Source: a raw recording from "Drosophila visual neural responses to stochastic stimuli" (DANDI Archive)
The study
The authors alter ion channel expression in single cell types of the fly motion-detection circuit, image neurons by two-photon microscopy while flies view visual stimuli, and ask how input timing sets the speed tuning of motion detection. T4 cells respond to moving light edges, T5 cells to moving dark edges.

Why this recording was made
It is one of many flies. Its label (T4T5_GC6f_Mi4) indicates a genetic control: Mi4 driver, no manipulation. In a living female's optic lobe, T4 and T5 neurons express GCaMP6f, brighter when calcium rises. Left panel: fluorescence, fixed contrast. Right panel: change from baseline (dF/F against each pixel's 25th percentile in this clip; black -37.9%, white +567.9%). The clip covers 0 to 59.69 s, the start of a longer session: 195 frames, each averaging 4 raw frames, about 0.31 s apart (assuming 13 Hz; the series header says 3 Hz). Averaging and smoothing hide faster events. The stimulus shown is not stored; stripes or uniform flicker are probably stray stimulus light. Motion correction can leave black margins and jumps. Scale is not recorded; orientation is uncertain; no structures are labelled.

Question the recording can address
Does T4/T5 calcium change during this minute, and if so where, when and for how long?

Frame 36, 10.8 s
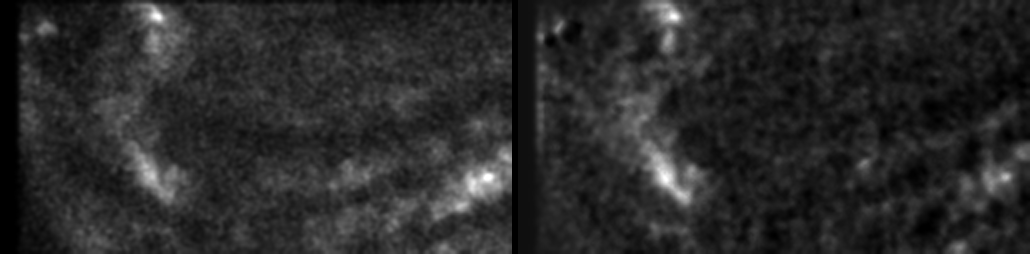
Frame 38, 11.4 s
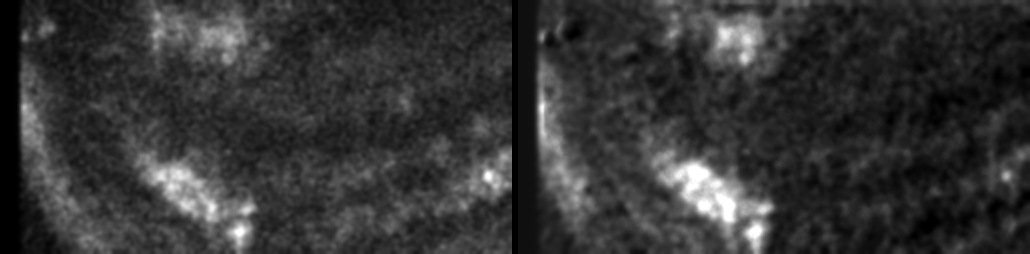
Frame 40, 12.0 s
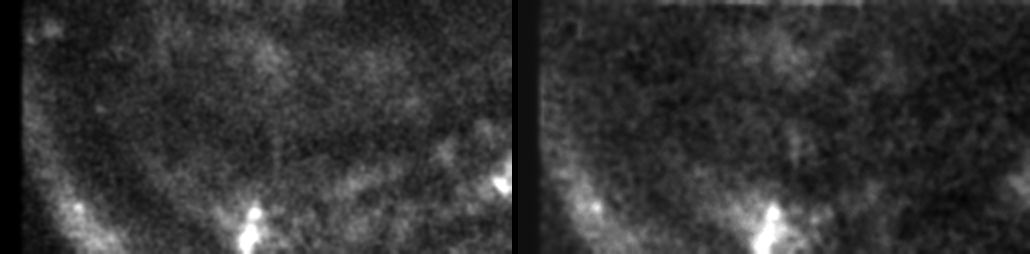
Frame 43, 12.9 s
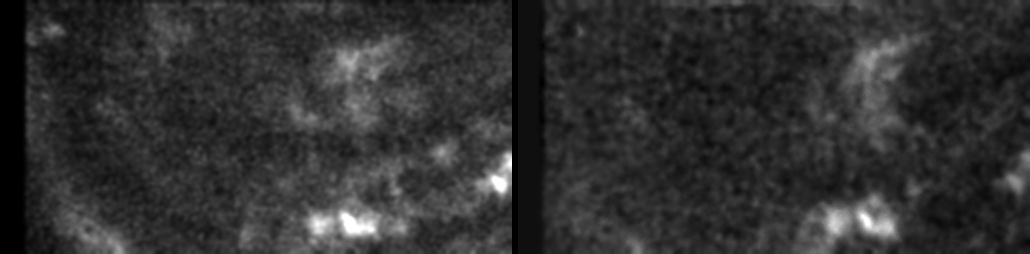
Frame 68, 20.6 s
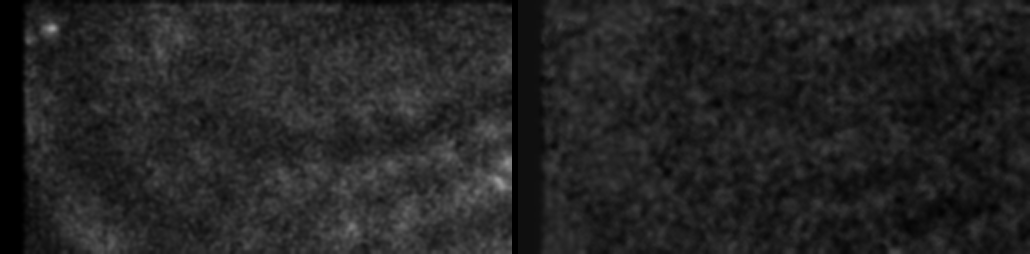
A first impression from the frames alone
One band responds when screen light rises and hardly at all when it falls, in every bout. Frames: the outer band's dF/F rises strongly in the three bouts with climbing background light (about 11.1-12.9 s, 34.8-36.6 s, 57.8-59.7 s). It is silent or nearly so in the two with falling light (21.8-28 s, 45.8-50 s), when the strip and bands are active. Its spread along its length reverses between bouts 1 and 3. Knowledge: T4 dendrites lie in the medulla and respond to light edges; T4 and T5 terminals share lobula plate layers. Inference: this is the T4 dendritic layer. The band lies against the motion-correction margin, so part of its edge signal is unreliable.

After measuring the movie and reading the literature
Outer band responds mainly to brightening light
In four of six flies a band at the edge of the imaged visual brain lit up more when the screen brightened than when it darkened, as expected if it holds the input branches of light-edge motion detectors (T4 cells), but in the fly first examined one end of the band also responded to one darkening.

First, what counts against the claim. The band does not ignore falling light throughout. In one of two falling bouts its lower end rose by dF/F 1.05, over half its response in the preceding rising bout. With a region chosen by brightness alone, rising and falling responses differ only 1.9-fold in that second pair. The tests that would fix identity (a T4-only driver, a medulla marker, the stimulus log, the rest of the session) cannot be run here.

T4 cells detect moving light edges and T5 cells dark edges. Their terminals share the lobula plate, but T4 dendrites lie in the proximal medulla and T5 dendrites in the lobula. A field that reaches the medulla should therefore show a band driven by light edges.

I registered the frames and subtracted background from tissue-poor pixels. In both complete rising bouts, all three stretches of the band rose by dF/F 1.8-6.4 (z 16-38); top and middle reached 0.2-1.0 in the falling bouts. A neighbouring strip and a top spot responded strongly to the first falling bout, so a response could have been detected. Stray light does not explain the transients: they end while the background stays high. Peak time runs down the band in the first rising bout and up it in the second (rho 0.99 and -0.89), as a retinotopic layer would show under opposed sweeps. That is two sweeps in one fly, and moving edges are inferred. In the third rising bout the 57-58 s bump coincides with image shift; the clear response starts near 59.4 s and is cut off.

Three of five other movies have such a band; two fields do not and cannot test it. Brightness-only regions gave larger rising than falling responses in 8 of 8 bout pairs over the four flies, including a CT1-toxin fly that, by label, lacks the Mi4 driver. In rec_15982639 the ON band faces a separate OFF band, which no averaging or motion correction would create. Its ON band was nearly silent in the last rising bout.

The lower-end response to falling light remains unexplained. It sits where small bumps also occur at 8 and 57 s, during image shifts, and focus correlation dips near its peak; but neither shift nor focus predicts the signal in quiet frames.

I put the T4 dendrite reading at 85%. It is ordinary: PMC5737883 already images T4 and T5 dendrites in one field. The source paper could not be opened, and the abstract does not mention the band. This is a check on labelling and polarity, not a new result.

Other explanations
1. Stray screen light alone. For: timing follows the screen. Against: the transient ends while the background stays high, survives subtraction and travels. Probability 0.02.
2. Margin or registration artefact. For: shifts of 5-7 px near 8.5, 48 and 57 s. Against: ON1 and ON2 maps fill the whole band at small mean shifts (0.6 and -0.3 px in x). Probability 0.02 for the main transients; about 0.5 for the 8 and 57 s bumps.
3. Indicator in another ON neuron such as Mi4. For: Mi4 driver present; Mi4 is ON (established knowledge). Against: a similar band in the CT1-toxin fly; the label puts the indicator in T4/T5. Probability 0.04.
4. T4-rich lobula plate terminals or T4 neurites beside the dendrites. For: some patches of the mixed field are ON-biased. Against: a dark gap separates the band, and an OFF band faces it in rec_15982639. Probability 0.07.

Lower-end OFF2 signal: it lies on the same spot (x about 90) as the 8 and 57 s bumps and as the bright static tissue, and focus correlation falls to 0.44 near its peak (0.61 mean, 0.81 at 52-56 s). But the 8 and 57 s bumps have good focus correlation (0.75, 0.76), and in quiet frames the signal barely follows focus (r -0.25) or shift (r -0.15). Movement, T5 neurites and a true OFF response are not separated.

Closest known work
Nearest: PMC5737883 (opened). Images T4 and T5 dendrites in one field by placing regions on medulla or lobula dendrites. Same: anatomy and the separation of the two pathways by place. Differs: one subtype (T4c/T5c), GCaMP6m, gratings. Nothing of substance is left as new; only this unlabelled fly, with apparently several subtypes and edge-like stimuli, is added.
PMC5582866 (opened): states T4 dendrites lie in the most proximal medulla layer, T5 dendrites in the innermost lobula layer, with T4 for increments and T5 for decrements (citing Maisak 2013).
PMC8371135 (opened) and PMC13211874 (opened): restate T4 ON and T5 OFF, computed at the dendrites.
PMC6338461, PMC5435463 (not opened, search results only): connectomes of T4/T5 inputs.

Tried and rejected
- Stray light as sole cause: rejected.
- Margin motion as cause of the main peaks: rejected.
- Circular choice of regions: repeated with brightness-only regions; direction held in 4 of 4 flies, but the main movie's ratio dropped to 1.9:1 in the second pair.
- Shift or focus as cause of the OFF2 bump: not settled. Correlation with x shift is -0.39 to -0.47 over 43-56 s, yet similarly shifted later frames stay near baseline; focus correlation dips near the peak.
- Mi4 as source: disfavoured, not excluded.
- The dark gap also rises in ON bouts by a few tens of raw units, so subtraction is imperfect; the band rises by hundreds.
- Could processing have made it? Four-frame averaging and smoothing blur timing and soften edges but cannot give opposite polarity in two bands of one movie. Motion correction can create margin signals and may explain the small bumps. The 60 s excerpt cuts the third rising bout and leaves two falling bouts. The dF/F baseline was not used: I worked on the fluorescence panel (8-bit, rescaled to raw units).

